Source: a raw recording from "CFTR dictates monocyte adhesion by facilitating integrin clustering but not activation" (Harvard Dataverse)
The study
The authors ask how the chloride channel CFTR, mutated in cystic fibrosis, affects monocyte adhesion and the integrins that mediate it. Monocytes were recorded under flow on three experiment days, with or without the chemokine CCL2 and with 0, 10 or 50 µM CFTR inhibitor. The paper describes a chamber coated with P-selectin and ICAM-1.

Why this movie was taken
It is one of several fields of the condition without inhibitor and without CCL2 (the latter inferred from the folder label), 8 September 2022. 'Adherence' names the assay, not what each cell does. The monocytes' source is not recorded for this assay. Single panel, transmitted light with DIC-like relief, no fluorescence; integrins are not labelled. A dark band at the top or bottom appears to be the channel wall. Flow is right to left (inferred). 512 x 512 px, about 0.97 µm per pixel (inferred); 30 raw frames, 0.1 s apart (inferred), 0 to 2.9 s, with fixed contrast and no registration or shading correction. Shear stress and time since flow began are unknown; no addition during the movie is recorded. Cell density differs between fields.

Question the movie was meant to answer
Without chemokine or inhibitor, how do monocytes behave on the coated surface under flow, and which, if any, stay in place or move over these 3 s?

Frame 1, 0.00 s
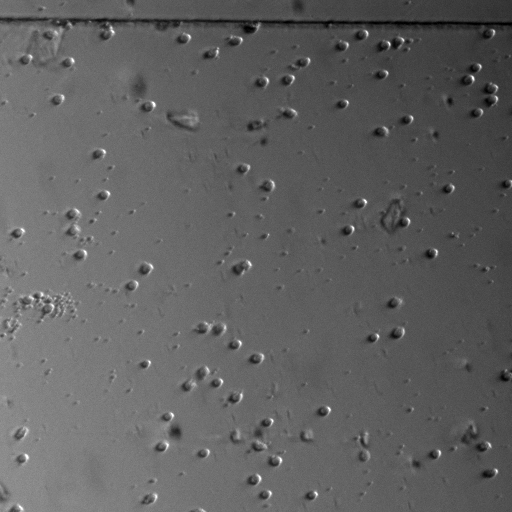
Monocytes are being carried by flow over a floor coated with P-selectin and ICAM-1, a stripped-down version of an inflamed vessel wall. In other work, PSGL-1 on the monocyte's microvilli forms fast, short-lived bonds with P-selectin that let the cell tether and roll. ICAM-1 is held by β2 integrins such as LFA-1, which bind it weakly while bent and firmly once extended and opened. CCL2, acting through CCR2, normally drives that switch. Here no chemokine is present and CFTR is not inhibited, so the movie probes baseline behaviour: whether selectin bonds and any integrins already active can hold cells against drag.

Several dozen monocytes already lie over the floor, most of them singly and some in pairs or small groups, and their sharp relief places them at or near the coated surface. Nearly all are compact and round, about 12 µm across, with no obvious spreading or polarised front, so few seem to have begun the flattening that can follow firm arrest. The much smaller particles between them may be platelets or cell fragments. The few flat, irregular bodies could be spread or damaged cells, or debris. One frame cannot separate arrested cells from slowly rolling or merely settled ones; displacement over the next 3 s will.

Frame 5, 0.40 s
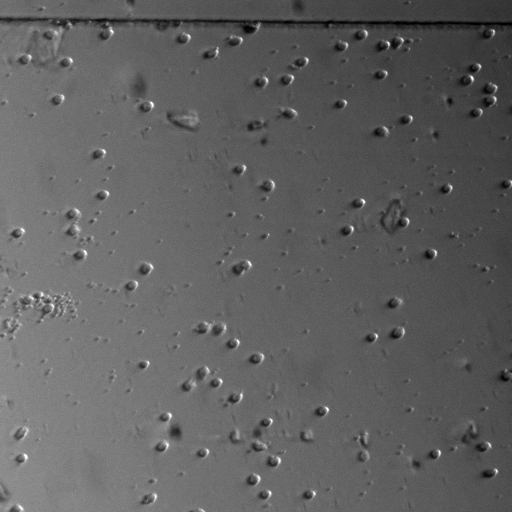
The monocytes divide into two behaviours. Many creep downstream, while others hold their place to within 0.1 µm. Most of the moving cells advance about 0.3–2 µm in 0.4 s, roughly 1–5 µm/s. One single cell in the upper middle surges about 3.5 µm by 0.30 s (up to 16 µm/s), then brakes to about 3 µm/s, as if new bonds caught it. The small particles and flat bodies on the floor do not shift, so this is real cell movement rather than stage drift. By 0.40 s a few faint streaks cross the field the same way, probably unbound cells or particles swept along above the floor at roughly 3 mm/s, so real flow is acting.

The movers stay compact and in focus near the floor, about a thousand times slower than those free bodies, as expected for rolling: P-selectin–PSGL-1 bonds probably break at the rear as new ones form ahead. Stationary cells lie near movers under presumably similar drag, which suggests that attachment strength differs from cell to cell. Without CCL2, the held cells may have some β2 integrin already active on ICAM-1, or simply more selectin bonds. An interval of 0.4 s cannot separate arrest from a pause or very slow rolling.

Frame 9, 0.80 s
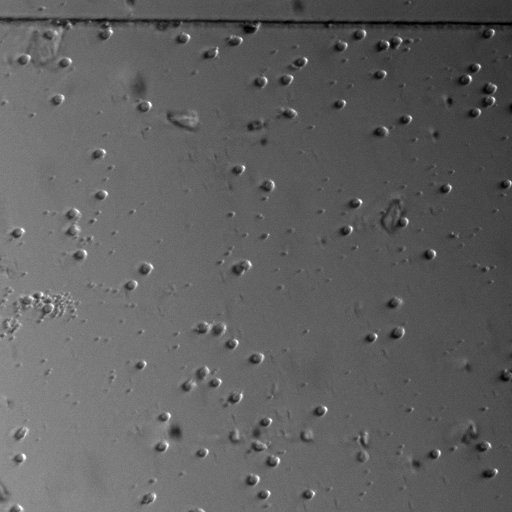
Adhesion stays a mix of slow rolling and holding. No cell lands from the flow or lets go; one more only creeps into view at the inlet edge. A small single monocyte in the lower left is now among the fastest, advancing about 3 µm (roughly 7 µm/s), as does the cell just downstream of the angular flat body. The one just downstream of the elongated flat body covers about 2 µm. Most other movers gain 0.5–1.5 µm, without a clear jump or stop.

In the cluster near the inlet side every monocyte creeps, one by only about 0.7 µm while the two just below it gain about 1.5 µm. A little farther downstream, one cell of a loose pair stays fixed while its partner rolls. Such close neighbours should feel similar drag, which strengthens the case that bond number or integrin state differs between cells. The close pair and several singles in the lower half have now held for 0.8 s, longer than a brief selectin bond would usually last, so several bonds, or some active β2 integrin, probably share the load. Another free body streaks past at millimetres per second, so still fluid is unlikely to explain the holding, although shear at the floor is unknown.

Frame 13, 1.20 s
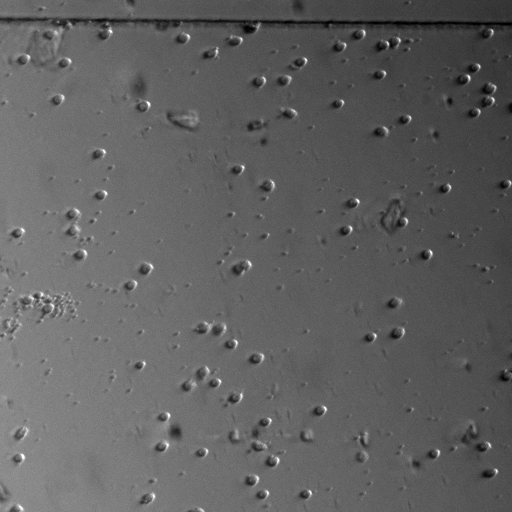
The moving monocytes are still rolling slowly without arresting or detaching, and their individual speeds fluctuate. A single cell upstream of and below the angular flat body is now the fastest, advancing about 3.4 µm, mostly in one burst near 1.0 s (up to 17 µm/s). A single near the lower edge covers about 3 µm and the cell just downstream of the angular body about 2.5 µm. The small lower-left monocyte that was fast earlier gains only about 1 µm. Two cells that had shifted less than 0.4 µm by 0.80 s, one near the channel wall and one at the lower right, now begin to roll by about 1 µm each. Such uneven speed fits cells whose number of load-bearing P-selectin–PSGL-1 bonds keeps changing, and it shows that a hold lasting most of a second can be temporary.

One of two neighbouring cells in the upper middle advances about 2 µm while its outline and internal relief change, as if a slightly uneven cell were turning; this hints at true rolling rather than sliding. The monocyte touching the angular body barely moves, perhaps partly because that body obstructs it. The close pair has now held for 1.2 s, which strengthens the case for multi-bond or integrin-supported holding without proving firm arrest.

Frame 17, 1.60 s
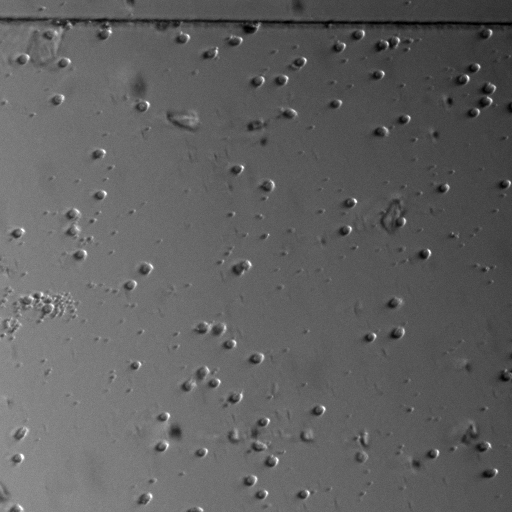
Rolling now looks stop-and-go in at least one monocyte. The small lower-left cell, which had slowed earlier, creeps only about 0.7 µm in 0.2 s and then slips nearly 4 µm downstream, briefly near 20 µm/s. Such a pause and slip would be expected if a few P-selectin–PSGL-1 bonds hold the cell, fail under load, and new ones catch it. A changing microvillus tether could produce the same motion, and neither is visible.

Other movers roll more evenly. The cell just downstream of the angular flat body and one of the upper-middle neighbours each advance about 2.7 µm. The monocyte touching the angular body creeps nearly 2 µm across its edge, so my suggestion that the body was obstructing it now looks weaker. In the inlet-side cluster, one monocyte creeps about 1 µm while the one just below it gains about 2 µm. An uneven cell near the lower edge, on the downstream side, is speeding up, covering about 2.3 µm against about 1.2 µm in the previous 0.4 s, as if its attachment were loosening. The close pair has stayed in place for 1.6 s without spreading, and no cell visibly detaches.

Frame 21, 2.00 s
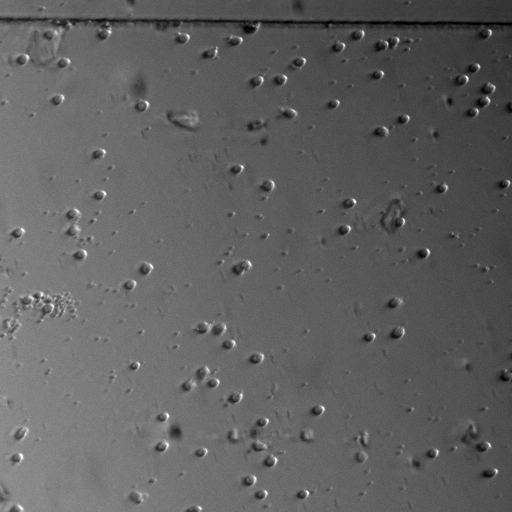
One monocyte abruptly gives way, the clearest loss of hold so far. This cell, near the lower edge on the downstream side, was already loosening: it creeps about 2 µm by 1.90 s, near 6 µm/s and faster than most rollers. It then slips about 6 µm more in the last 0.1 s (at least 60 µm/s), and its crisp relief turns into a smeared, uneven outline. Probably its last few load-bearing P-selectin–PSGL-1 bonds failed in quick succession, since each break shifts force onto the rest. In other work, neutrophils on P-selectin jump forward when a load-bearing tether breaks, and jump farthest when several break together (PMC4928115). The smear keeps a faint imprint of the cell's old position, so it is mostly motion during the exposure; whether the cell detaches or is recaptured remains open.

Its neighbours show no such jump. A single cell just downstream of the inlet-side cluster rolls about 2 µm, and in that cluster the cells creep about 1–2 µm. The close pair has now held for 2.0 s. The other movers do not speed up at the moment of the slip, so a general surge in flow is unlikely, and a local bond failure fits better.

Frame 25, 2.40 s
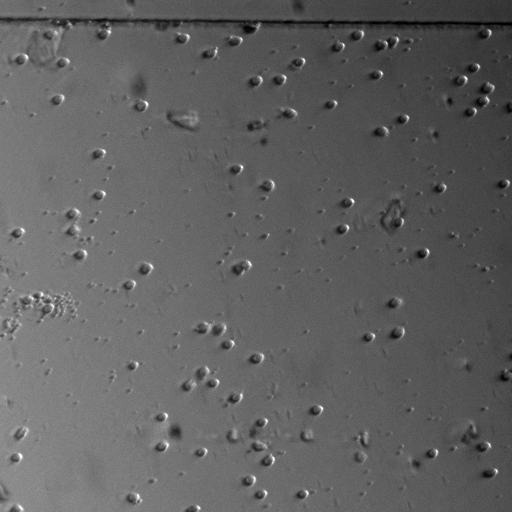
The monocyte that lost its hold has been caught again, so its slip was not a detachment. It travels about another 3 µm, some 2 µm of it in the first 0.1 s, then slows to about 3 µm/s by 2.40 s with crisp relief restored. It has thus returned to slow rolling rather than stopping. Rapid recapture fits new P-selectin–PSGL-1 bonds, or an extending membrane tether, taking up the load close to the floor. Integrin help is possible but not required, and nothing here amounts to arrest.

Elsewhere, rolling continues without a jump. The single just downstream of the inlet-side cluster advances about 2.5 µm, the two cells downstream of the angular body about 2 µm each, and the cell touching that body about 1 µm. The close pair has now held for 2.4 s, still round. Without added CCL2, this surface supports both slow rolling and lasting hold, and one failed hold was rescued within about 0.2 s.

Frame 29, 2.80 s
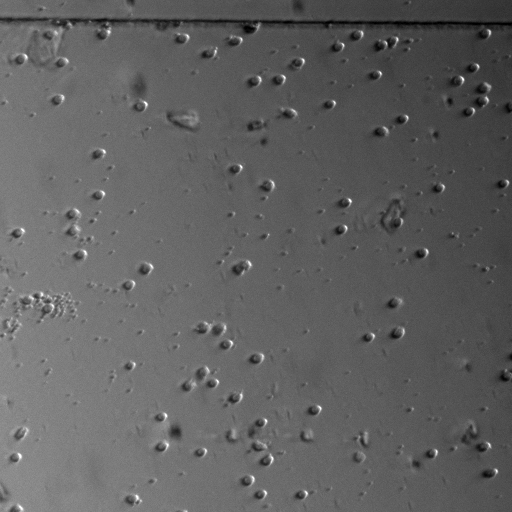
A monocyte in the inlet-side cluster that had crept steadily at about 2 µm/s breaks into faster rolling. It gains about 3 µm by 2.80 s, mostly after 2.50 s, while its angular outline turns flatter, as expected if an uneven cell rotates. Probably enough load-bearing bonds failed for the rest to act as a rolling tether. Its neighbour just downstream also covers about 3 µm, so local flow or cell interactions may contribute, but the cell just below it gains only about 0.5 µm.

Near the lower edge, a partly visible monocyte creeps a few micrometres until 2.60 s, is smeared at 2.70 s, and by 2.80 s is reduced to a sliver about 12 µm downstream with sharp relief again. This was probably a slip that ended at the edge of the view rather than a detachment. The small lower-left monocyte also slips again, gaining nearly 3 µm.

Other movers mostly roll 0.3–2 µm, and the close pair has now held for 2.8 s without spreading. Without added CCL2, attachment on this surface ranges from persistent hold to rolling with sudden slips; whether β2 integrins support the hold remains unresolved.

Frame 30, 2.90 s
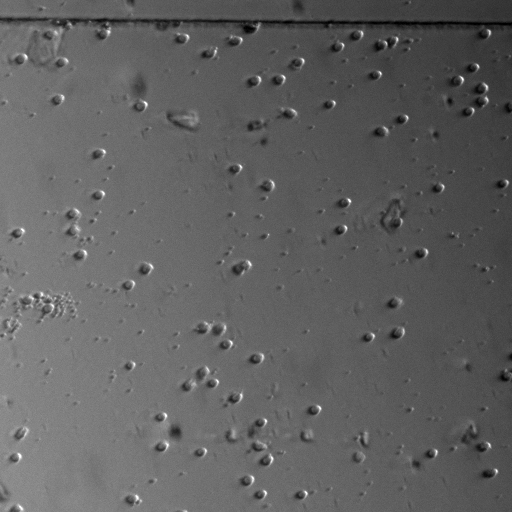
The inlet-side monocyte that sped up keeps rolling fast instead of being slowed again: it gains about 2 µm in this 0.1 s (roughly 20 µm/s), and its flattened outline becomes rounder. That change fits an uneven cell turning over, with too few load-bearing P-selectin–PSGL-1 bonds left to slow it, though deformation is not excluded. Its close neighbours gain about 0.5 µm at most, which weakens my earlier suggestion that local flow contributed and favours bond failure within this one cell. The sliver of monocyte at the lower edge stays almost in place, so that cell has been caught again.

Elsewhere, movers advance about 0.1–0.7 µm, and the close pair has held, still round, for the full 2.9 s.

Without added CCL2 or inhibitor, then, this surface supports slow, uneven rolling alongside holding that is brief in a few cells and lasts the whole movie in others. Whether that lasting hold needs active β2 integrin on ICAM-1, or just many selectin bonds, is open: neutrophils can adhere firmly to P-selectin alone without chemokine (PMC5291781). Integrin blockade at a known shear would decide.

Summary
Flow drags monocytes over P-selectin and ICAM-1, and each cell's hold depends on how many bonds share the load. In other work, rapidly exchanging P-selectin–PSGL-1 bonds support rolling, while activated β2 integrins on ICAM-1 support arrest. Here a few unbound bodies streak past at about 3 mm/s. Roughly 40 monocytes creep about 2–17 µm downstream over 2.9 s, averaging 0.6–6 µm/s, while about 25, including the close pair, shift less than 0.4 µm, most of them less than 0.1 µm. No clearly tracked cell falls in between. Rolling is uneven: the upper-middle single covers about 4 µm by 0.40 s, then only about 4 µm more. Two cells nearly still until about 0.8 s then roll. One monocyte near the lower edge creeps faster and faster, slips about 8 µm between 1.9 and 2.1 s, and is caught again, returning to slow rolling, probably through new bonds or a tether. An inlet-side cell that had crept at about 2 µm/s speeds up after 2.50 s, reaching about 20 µm/s by 2.90 s. The monocytes stay mostly compact, with no clear spreading.

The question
The movie answers this partly. Without CCL2 or inhibitor, monocytes show mixed behaviour: most roll slowly and unevenly, while a large minority stays in place. A second field of this condition shows the same split, with about half the cells held. The 0.00 and 2.90 s frames separate the two groups, since the floor particles do not move. The 0.80, 1.60 and 2.40 s frames show uneven progress, and 1.60–2.40 s brackets the slip and recapture. No detachment is seen; a monocyte at the lower edge slipped mostly out of view after 2.60 s, but its visible sliver then stayed put. Three seconds cannot establish firm arrest, and with shear at the floor unknown and integrins unlabelled, the cause of holding is unresolved. Neutrophils can adhere firmly to P-selectin alone (PMC5291781), and PSGL-1 engagement can itself prime β2 integrins in HL-60 cells (PMC3849276). Without inhibitor fields to compare, this says nothing about CFTR's effect.

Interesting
1. Isolated held monocytes cover about 13% more area than isolated rolling ones, with much overlap. They could have more contact area, be activated, or belong to another subset, though larger cells also feel more drag. Confidence is low to moderate. Measure size against displacement across fields, with CD14/CD16 staining and β2 blockade.

2. The recaptured monocyte leaves a small body on its upstream side. The body stays fixed to the floor while the cell creeps about 1 µm away from it between 2.40 and 2.90 s. A similar fixed body appears behind the small lower-left cell after its 1.5 s slip. Both spots were covered by the cells before, so these may be floor particles uncovered by the slip, or membrane anchors left behind by a tether. I am fairly sure they are fixed, but not what they are. CD41 and membrane labels at higher magnification would help.

3. Two pale, low-relief bodies in the lower half creep about 4–6 µm, while a similar one holds. One of them moves in step with a dark out-of-focus body about 22 µm away, while a nearby rolling cell does not, so the two may be joined by a strand or clump. If they are damaged cells, surface ligands or passive drag may suffice for creeping. Confidence in the motion is moderate, in identity low. Test with a viability dye, fixed monocytes and PSGL-1 blockade.

